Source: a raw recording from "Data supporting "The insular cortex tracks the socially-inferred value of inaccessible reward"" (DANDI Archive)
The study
The authors image the anterior insular cortex of male mice trained that a cue predicts chocolate milkshake. On separate days the cue plays with the reward out of reach while three, one or no other mice can get it; a test with innocuous and painful stimuli follows. They ask how the insula represents a reward only others can reach, and whether social exclusion changes responses to pain.

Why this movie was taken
It is one of many recordings, not chosen for what it shows, and may be uneventful. It is from the touch and pain test after a tone-only control session (no mouse could reach the milkshake). Awake wild-type C57BL/6J male Cage19-M2, intermediate rank; head-mounted one-photon miniscope through a GRIN lens; GCaMP7f brightens when neurons are active. Left: fluorescence. Right: same field, dF/F against each pixel's 25th percentile in this clip, -3.9% (black) to +53.2% (white). The clip runs 0 to 59.7 s, 200 frames about 0.3 s apart (each averages 3 raw frames), from 8.5 min into a 22 min recording. Pressure (2.0 g von Frey filament) at 14.8 s, time approximate. No scale. Stored motion-corrected, 8-bit and apparently spatially filtered: dF/F is only relative and dark halos may be artefacts. The picture may be rotated or mirrored.

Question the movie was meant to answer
Does activity in the field change around the filament touch, and if so where, when and for how long, compared with the rest of the clip?

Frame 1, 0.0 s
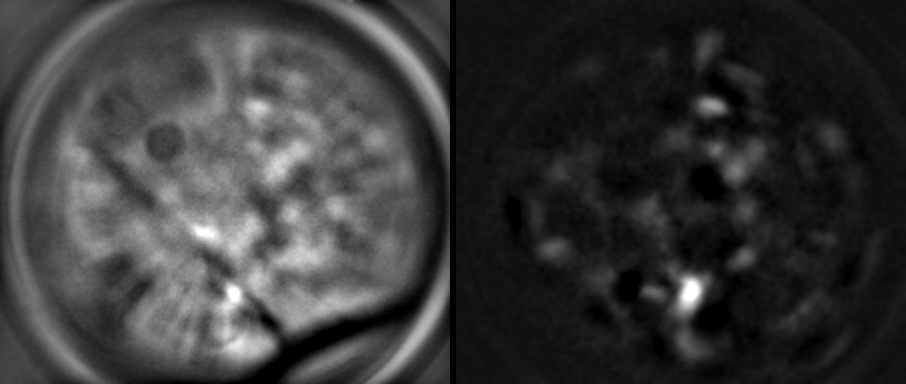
The anterior insular cortex of an awake mouse is already active before any touch, with a small, scattered set of neurons firing above their own resting level. Spikes open voltage-gated calcium channels, and calcium binding makes GCaMP7f brighten and then fade over roughly a second or less after a short burst, so each glowing patch reports recent firing by one cell or a few overlapping ones. Blood absorbs the light, so the thick dark band at the lens edge and the thin oblique line joining it are probably vessels.

The strongest activity sits beside that thin vessel, near the thick one, where a compact, soma-like spot reaches the top of the dF/F scale. Weaker patches are spread through the cell-rich tissue on the far side of the vessel, while most of the field stays near baseline. The dark pits beside active cells may be filtering artefacts, so I would not read them as inhibition.

From other work, the insula combines touch, pain, visceral and taste signals with arousal and expectation. The 2 g filament, due near 14.8 s, will press on skin mechanoreceptors and possibly some nociceptors. Any response must stand out from this ongoing firing, which probably reflects internal state or movement.

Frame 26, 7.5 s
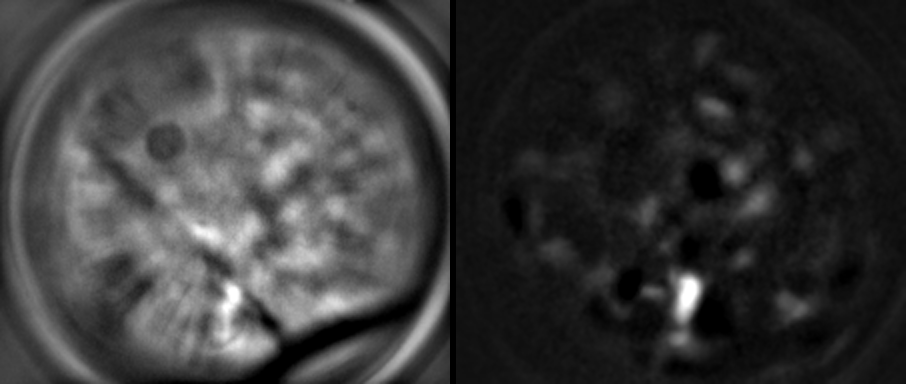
Before the touch, the insula keeps up a slowly shifting pattern of spontaneous firing: individual cells or small groups rise and fall at different times, with no field-wide surge. In the cell-rich tissue, one soma-sized patch brightens to a peak around 2.4 s, then fades over several seconds. That is slower than GCaMP7f clears after a short burst, so its firing probably tapers off. A new patch near the thick vessel appears by 5.1 s and persists, and another lights up beside the fading patch by 7.5 s, while several of the initially active patches dim.

The source beside the thin vessel stays at the top of the scale throughout, suggesting sustained firing, although slow changes in blood volume or focus could contribute. It now extends toward the lens edge, so my "compact, soma-like spot" may be overlapping cells or a cell with its process.

This turnover sets the bar for a touch response: one patch brightening would not be enough.

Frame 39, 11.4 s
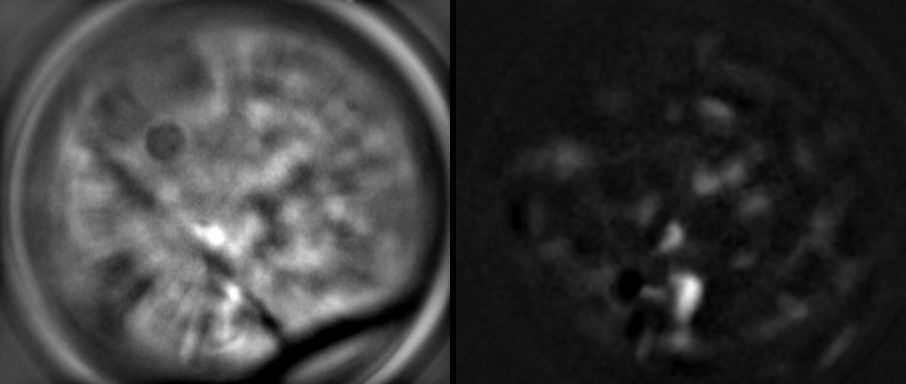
The insula shifts its firing to other cells with the touch still about three seconds away. A source on the cell-rich side of the thin vessel begins to brighten around 8.7 s and climbs until about 11 s. GCaMP7f rises much faster than this, so the cell is probably firing repeatedly. Tissue on the other side of the field also brightens, from about 8 s to a peak near 11 s, while the patch near the thick vessel and one in the cell-rich tissue fade after about 8 s. The strongest source dims only slightly, though it is at the top of the scale for most of this time, so changes in its firing would be hidden.

One dark pit in the cell-rich tissue fills in and becomes a bright patch by 10.8 s while its active neighbour dims only modestly. That pit was therefore probably not just a filter halo; a cell there may have gone from quiet to firing. The tissue as a whole stays in register, so sideways movement is an unlikely cause. Faint streaks toward the thick vessel mostly run along the lens edge, as off-axis cells would if smeared by the lens's astigmatism (PMC10838304). A small focus or blood-volume change remains possible.

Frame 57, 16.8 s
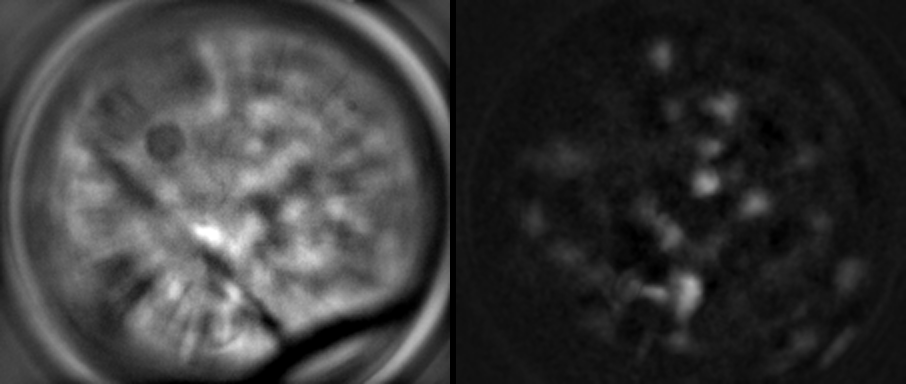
Around the touch, a few insular neurons start firing, and only some fit the stimulus. One cell in the cell-rich tissue begins to brighten at about 13.8 s, a second before nominal contact, and peaks near 15.0 s. A fine process lights up with it, clearest at 15.3 s, running from the soma toward the thin vessel; this is probably a neuron with calcium filling a dendrite as it fires. The same cell gave an equally large transient near 8 s, so touch is not needed to explain this one.

Three sources are better timed, all turning up at 14.7-15.0 s: a patch in the middle of the cell-rich tissue that had been dimming and now climbs until 16.5 s, a fainter source beside it, and one beside the thin vessel. The last two are still climbing at 16.8 s. Their shared onset could reflect touch or arousal, but their size is within the range of earlier spontaneous events.

Other cells began too early: a patch near the lens edge rises from about 12 s, and a source fills a pit across the thin vessel from about 12.3 s. The strongest source slowly dims. No field-wide surge appears, although the stored spatial filtering would hide a uniform one. One trial cannot separate a sparse touch response from ongoing turnover.

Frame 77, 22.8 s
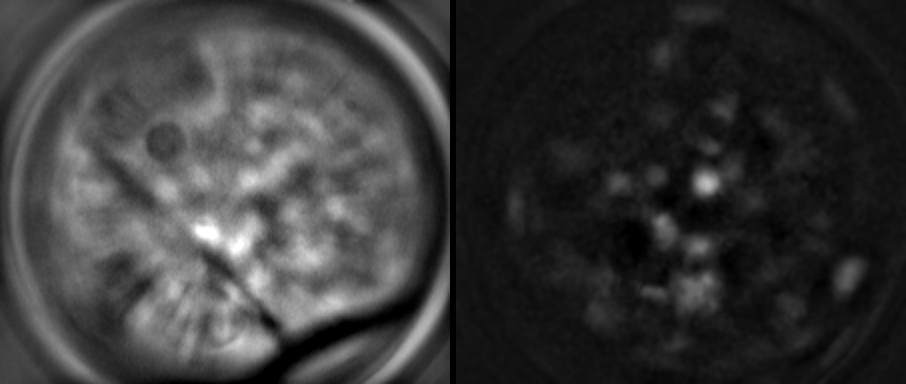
The insula keeps handing firing from cell to cell after the touch, without a field-wide surge. The soma-sized patch in the middle of the cell-rich tissue, bright at 16.8 s, dims until about 20.7 s, then climbs quickly to its interval peak by 22.8 s. This second rise comes some 6-8 s after nominal contact and is larger than the one at contact, so the cell can evidently become active without being time-locked to the filament. That weakens any reading of its earlier brightness as a touch response, although delayed reactions such as movement or arousal remain possible. A neighbouring patch, the cell that peaked near 15.0 s, fades steadily throughout.

Beside the thin vessel, the source that turned on at about contact keeps climbing for some 5 s, to about 20 s, then eases. A climb that long suggests repeated firing outlasting a brief touch, so it is the candidate that best fits a prolonged reaction, if it is one. An adjacent source emerges by 20.7 s and persists, and another cell by the vessel brightens from about 16.5 to 20 s. Near the lens edge, another patch brightens from about 20 s. Meanwhile the formerly strongest source dims and broadens into a grainy cluster, consistent with overlapping cells whose shares of the signal are changing, though a slight focus change could contribute.

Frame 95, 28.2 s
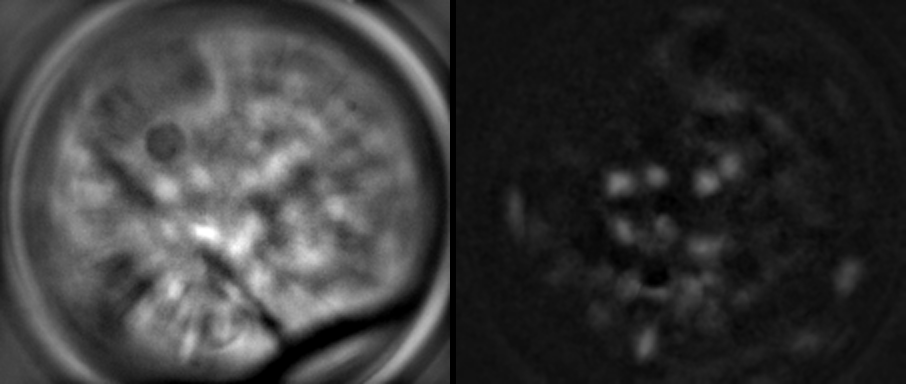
The insula passes firing between neighbouring cells some 8-13 s after the touch, again without a field-wide surge. In the middle of the cell-rich tissue, the patch that led at 22.8 s peaks at about 23.4 s and then dims steadily, halving in about 5 s, as an adjoining soma-sized patch brightens until about 25 s and then slowly fades. The lead patch falls more slowly than GCaMP7f clears after a short burst, so its cell is probably still firing at a declining rate, or is clearing a heavy calcium load slowly. Two cells on the near side of this tissue, by the thin vessel, brighten together to about 25.8 s; the fainter then holds while the brighter loses about a fifth by 28.2 s.

Across the thin vessel, a patch toward the lens edge turns on between 25.5 and 26.7 s, and a former dark pit gains a source by about 27 s that strengthens by 28.2 s. The grainy cluster keeps fading. Such staggered onsets suggest ongoing turnover more than a lasting touch response, though delayed arousal or movement could contribute.

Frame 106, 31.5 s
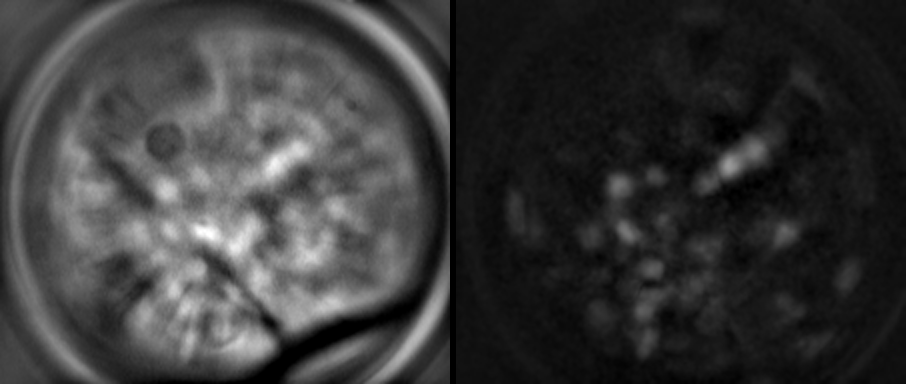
The insula recruits a small cluster of neighbouring neurons in the middle of the cell-rich tissue, some 13-17 s after the touch. In a row of three soma-sized patches, the one nearest the thin vessel goes on fading. The outermost is already emerging at 28.2-28.8 s, before the middle one, which had dimmed, climbs again from about 30.0 s to become the strongest by 31.5 s. These separate time courses suggest several cells rather than one, and their order does not fit a simple wave along the row. The rise over about 1.5 s probably reflects repeated firing, perhaps with shared input.

Farther out, another patch emerges by about 29.7 s and strengthens, while a broad patch between it and the thin vessel fades. The dark pit near the vessel's tip fills in from about 29 s and holds a source by 30.9 s. The tissue stays in register, so a cell starting to fire there is likelier than movement. More sources start within two seconds of 28 s than did at nominal contact, with no stimulus logged here, so this looks like ongoing turnover rather than a direct touch response.

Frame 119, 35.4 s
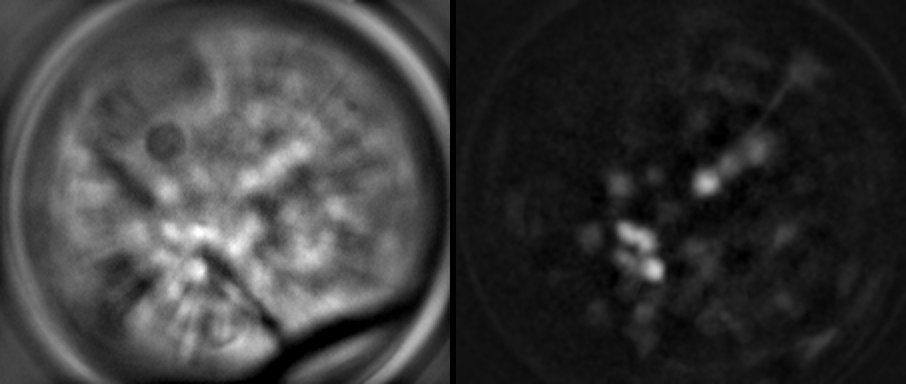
The insula concentrates its firing in a few neighbouring cells about 17-21 s after the touch, while several scattered sources nearer the lens edge dim. Beside the thin vessel's tip, the compact soma-sized source that filled the dark pit keeps climbing, and from about 32 s an elongated patch next to it, probably two overlapping cells, climbs too; both are still strong at 35.4 s. This slow, partly shared climb suggests repeated firing, possibly driven by common input.

In the row of three, the lead passes back: the patch nearest the thin vessel recovers from about 33.6 s to become the strongest, as the middle one fades. A fine line beyond the row, faint at first and clear by 34.2 s, joins its outer end to a diffuse patch nearer the lens edge that has brightened as well. A neurite filling with calcium explains it better than a capillary edge revealed by movement, because the tissue stays in register, but which cell it belongs to is unclear. This is among the strongest local activity since the touch, yet its lateness argues against a direct touch response.

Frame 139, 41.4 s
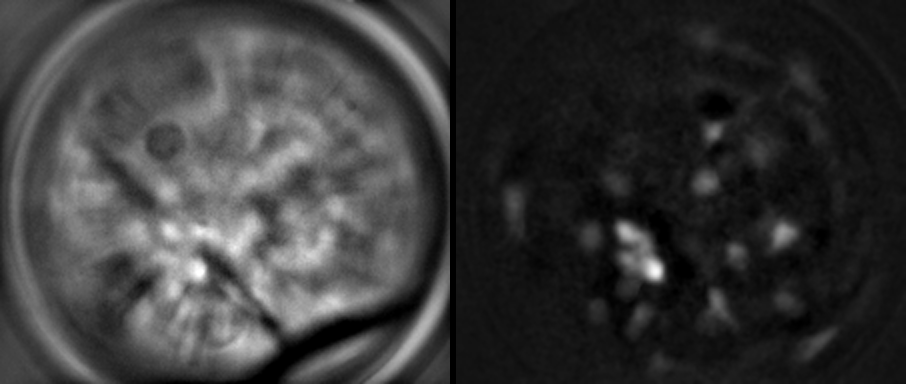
The insula moves its firing away from the row of three and toward the far side of the cell-rich tissue, about 21-27 s after the touch. After a peak near 36 s, the row dims over some 5 s: the middle cell drops most, while the cell nearest the thin vessel loses about half but stays the brightest, probably as firing tapers off or calcium clears. The fine line beyond the row fades over the same period, while the diffuse patch at its outer end stays lit. That fits a neurite falling quiet better than reversal of a tissue shift.

Farther out, the patch that lit up around 30 s re-brightens: a diffuse glow appears by about 36-37.5 s and condenses into a compact source by 40.5 s. This probably reflects out-of-focus cells or processes quieting while one cell keeps firing. Two further sources emerge nearer the thick vessel by 39.3-40.5 s, and two small spots by 41.4 s, one beside a new dark pit, so filtering could contribute there.

The compact source at the vessel's tip reaches the top of the scale by 37.5 s, peaks near 39 s and eases only slightly, suggesting sustained firing. These scattered onsets again favour ongoing turnover over a touch response.

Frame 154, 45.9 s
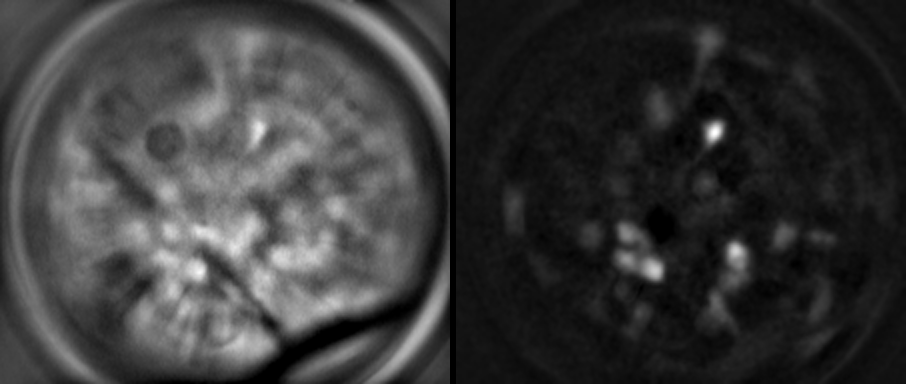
A single neuron in the quieter tissue away from the thick vessel fires strongly about 27-29 s after the touch. It is one of the small spots seen at 41.4 s, and it climbs to the top of the scale by about 43 s, stays there until about 45 s, then eases. A fine, straight process lights up with the soma from about 42.0 s, pointing toward the cluster at the thin vessel's tip, and fades to a short stub by 45.9 s. Their shared timing suggests spike-driven calcium entry in one cell and its neurite, probably a dendrite. I had allowed for filtering at this spot; neuronal firing now explains it better, although the neighbouring pit remains ambiguous.

In the cell-rich tissue, one source strengthens in two steps, up to about 43 s and again from 45 s with a flat stretch between, as two bouts of firing would give. A fainter neighbour appears by 44.4 s, while the compact source farther out fades. The vessel-tip cluster dims modestly as a pit deepens beside it. One of the clip's clearest events is therefore late and confined to one cell, not evidently touch-driven.

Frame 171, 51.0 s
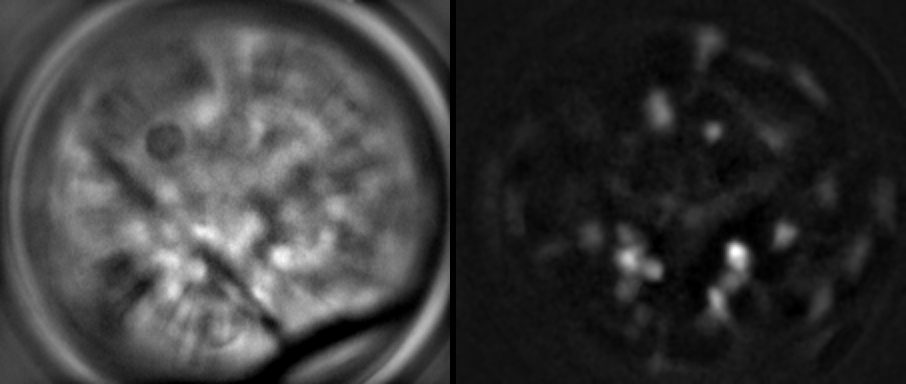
The neuron that fired in the quieter tissue winds down as the insula's strongest activity returns to the cell-rich tissue, 31-36 s after the touch. Its soma dims over about 5 s and its neurite drops out by 47.7 s. The thin process probably clears calcium faster, or simply falls below detection first; the slow somatic decline suggests tapering firing or slow clearance after strong calcium loading. Nearby, an elongated patch in the quieter tissue climbs to about 49 s, and a source near the lens edge, with a short process of its own, peaks near 47 s.

In the cell-rich tissue, one source reaches the top of the scale by 47.7 s and stays near it, suggesting sustained firing. Its neighbour toward the thin vessel and the compact source farther out brighten only from about 49.5-50 s. At the thin vessel's tip, the compact source dims while an adjoining cell takes the lead by 47.7 s and another appears beside it by 48.6 s.

The pit beside that cluster fills in as the compact source dims, which fits a shrinking filter halo, though it lies where a cell fired after the touch, so that cell may be resuming. Faint streaks near the lens edge run along the rim and fade like calcium transients, so they are probably off-axis cells smeared by lens astigmatism (PMC10838304). These staggered changes still point to ongoing turnover.

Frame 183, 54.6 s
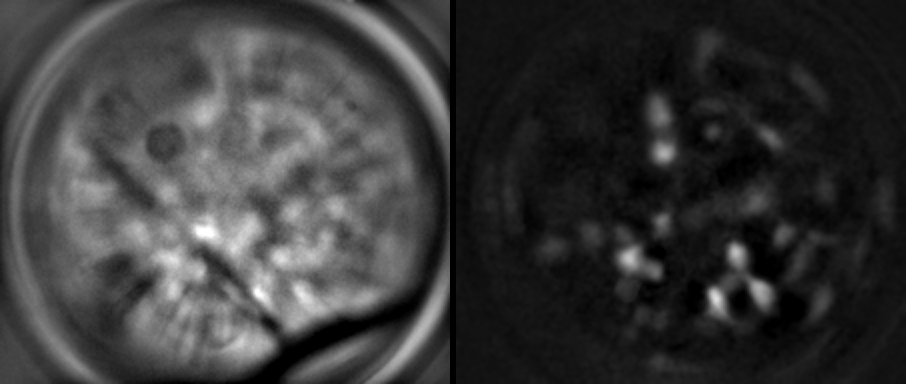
Neighbouring insular neurons in the cell-rich tissue take over from one another 37-40 s after the touch, again without a field-wide surge. The source that led at 51.0 s dims gradually. Beside it, a cell barely visible at 51.6 s climbs steadily until 54.6 s, a rise slow enough to suggest repeated firing. Its teardrop shape tapers toward the fading leader, perhaps showing a proximal dendrite, though overlap with the neighbour's blur could look the same. The source closer to the thin vessel dips until about 52.8 s, then recovers to rival it, while the patch linking it to the leader fades. Pits deepen beside the brightening cells, which fits filter halos better than inhibition.

In the quieter tissue, a compact soma-sized source appears by about 52.2 s and strengthens through 54.6 s, next to an elongated patch that changes little. The vessel-tip cluster stays active. These separate time courses again fit ongoing turnover, with no visible link to the filament.

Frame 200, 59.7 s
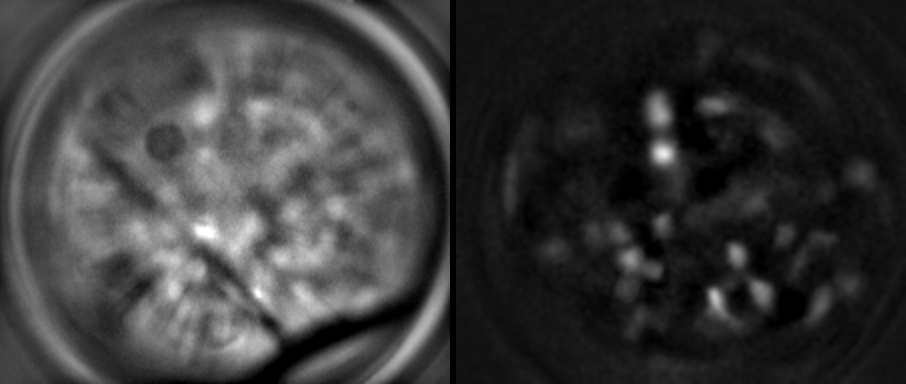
The insula ends the clip still handing firing between cells, now 40-45 s after the touch. In the quieter tissue, the compact soma-sized source keeps climbing to the top of the scale by about 57-58 s, then eases slightly, and the elongated patch beside it now climbs with it to a peak near 58 s. Rises of several seconds suggest repeated firing. Their joint climb could mean shared input or overlapping blur, but the elongated patch had risen alone some ten seconds earlier, so they are probably separate cells. The dark areas deepening around the pair are probably filter halos.

In the cell-rich tissue, the teardrop cell and the former leader fade while the source nearest the thin vessel peaks around 56 s, then declines. The cell that peaked near 8 s and near 15.0 s fires again, equally brightly, at about 56 s, with a broad faint band beside it that may be out-of-focus processes. The source beside the thin vessel that turned on at contact also peaks again at about 56 s, close to its earlier height. The vessel-tip cluster dims as a neighbour brightens by 58.8 s.

Cells active around contact thus repeat those events with no stimulus logged, and spontaneous events match or exceed the few changes near 15-17 s. The field therefore shows no clear touch response, although one trial cannot exclude a sparse one.

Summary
Neurons in the anterior insula of this awake mouse fire in small, shifting groups. Their spikes admit calcium, which brightens GCaMP7f, so each patch reports recent firing by one cell or a few overlapping ones. From other work, the insula combines touch, pain and visceral signals with arousal.

Scattered cells were active before contact, most strongly beside the thin vessel. That source faded from about 11 s and became grainy by about 23-28 s. Around the nominal touch at 14.8 s, a few cells changed, one with a fine process visible. Cells at the thin vessel's tip strengthened from about 29 s to a peak near 39 s, and a row of neighbouring cells in the cell-rich tissue peaked around 31-36 s. One neuron in the quieter tissue fired strongly at 42-45 s, with its process visible. Activity then returned to the cell-rich tissue at 47-56 s, and another source in the quieter tissue peaked near 57-58 s. No field-wide surge appeared, but the stored filtering holds the frame average constant and would hide a uniform one. Multi-second rises suggest repeated firing. The tissue as a whole stays in register, so sideways movement explains little; focus or blood-volume changes may contribute.

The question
The movie answers this only partly. It shows no clear activity change tied to the filament. The best-timed candidates are three sources that turn up together at 14.7-15.0 s: a patch in the middle of the cell-rich tissue, a fainter one beside it, and one beside the thin vessel that climbs to about 20 s. A fourth cell peaks at 15.0 s but starts about a second too early, and fires equally brightly near 8 s and 56 s. The middle patch rises higher at about 23 s and 36 s, and the vessel-side source again near 56 s, none at a logged stimulus. Among the 35 brightest sources, 3-4 started within about two seconds of contact, against a typical 2 and up to 7 near 28 s and 49 s, so the number is unremarkable. A response in a third of the sources would probably have stood out; one in a few would not. With one trial, approximate timing and only relative dF/F, a sparse or delayed response cannot be excluded, and this says nothing about exclusion or pain.

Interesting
1. One neuron and a fine, straight process brightened together from about 42 s, and the process faded first. Another cell showed a process near 15.3 s. These are probably dendrites filled with calcium during strong firing. I am fairly confident that soma and process belong together, less so that they are dendrites. Two-photon imaging of sparsely labelled cells could test this.

2. Neighbouring cells traded the lead over several seconds, as in the row near 31-36 s and the cell-rich tissue near 51-55 s. This could reflect local competition or shared input with different delays, but chance and overlapping blur are real alternatives. Most strong events also fade slowly, with time constants of about 5-17 s, so onsets are better evidence of a hand-off than fading is. Source extraction on the raw data, with time-shuffled controls, would show whether hand-offs exceed chance.

3. The dominant source beside the thin vessel faded from about 11 s over roughly 25-30 s, while the vessel-tip cluster rose only from about 29 s. This could be a slow change of internal state; I am unsure, because the source was at the top of the scale before it faded and focus or blood volume could drift. Pupil and movement recording with a calcium-independent reference signal could separate these.

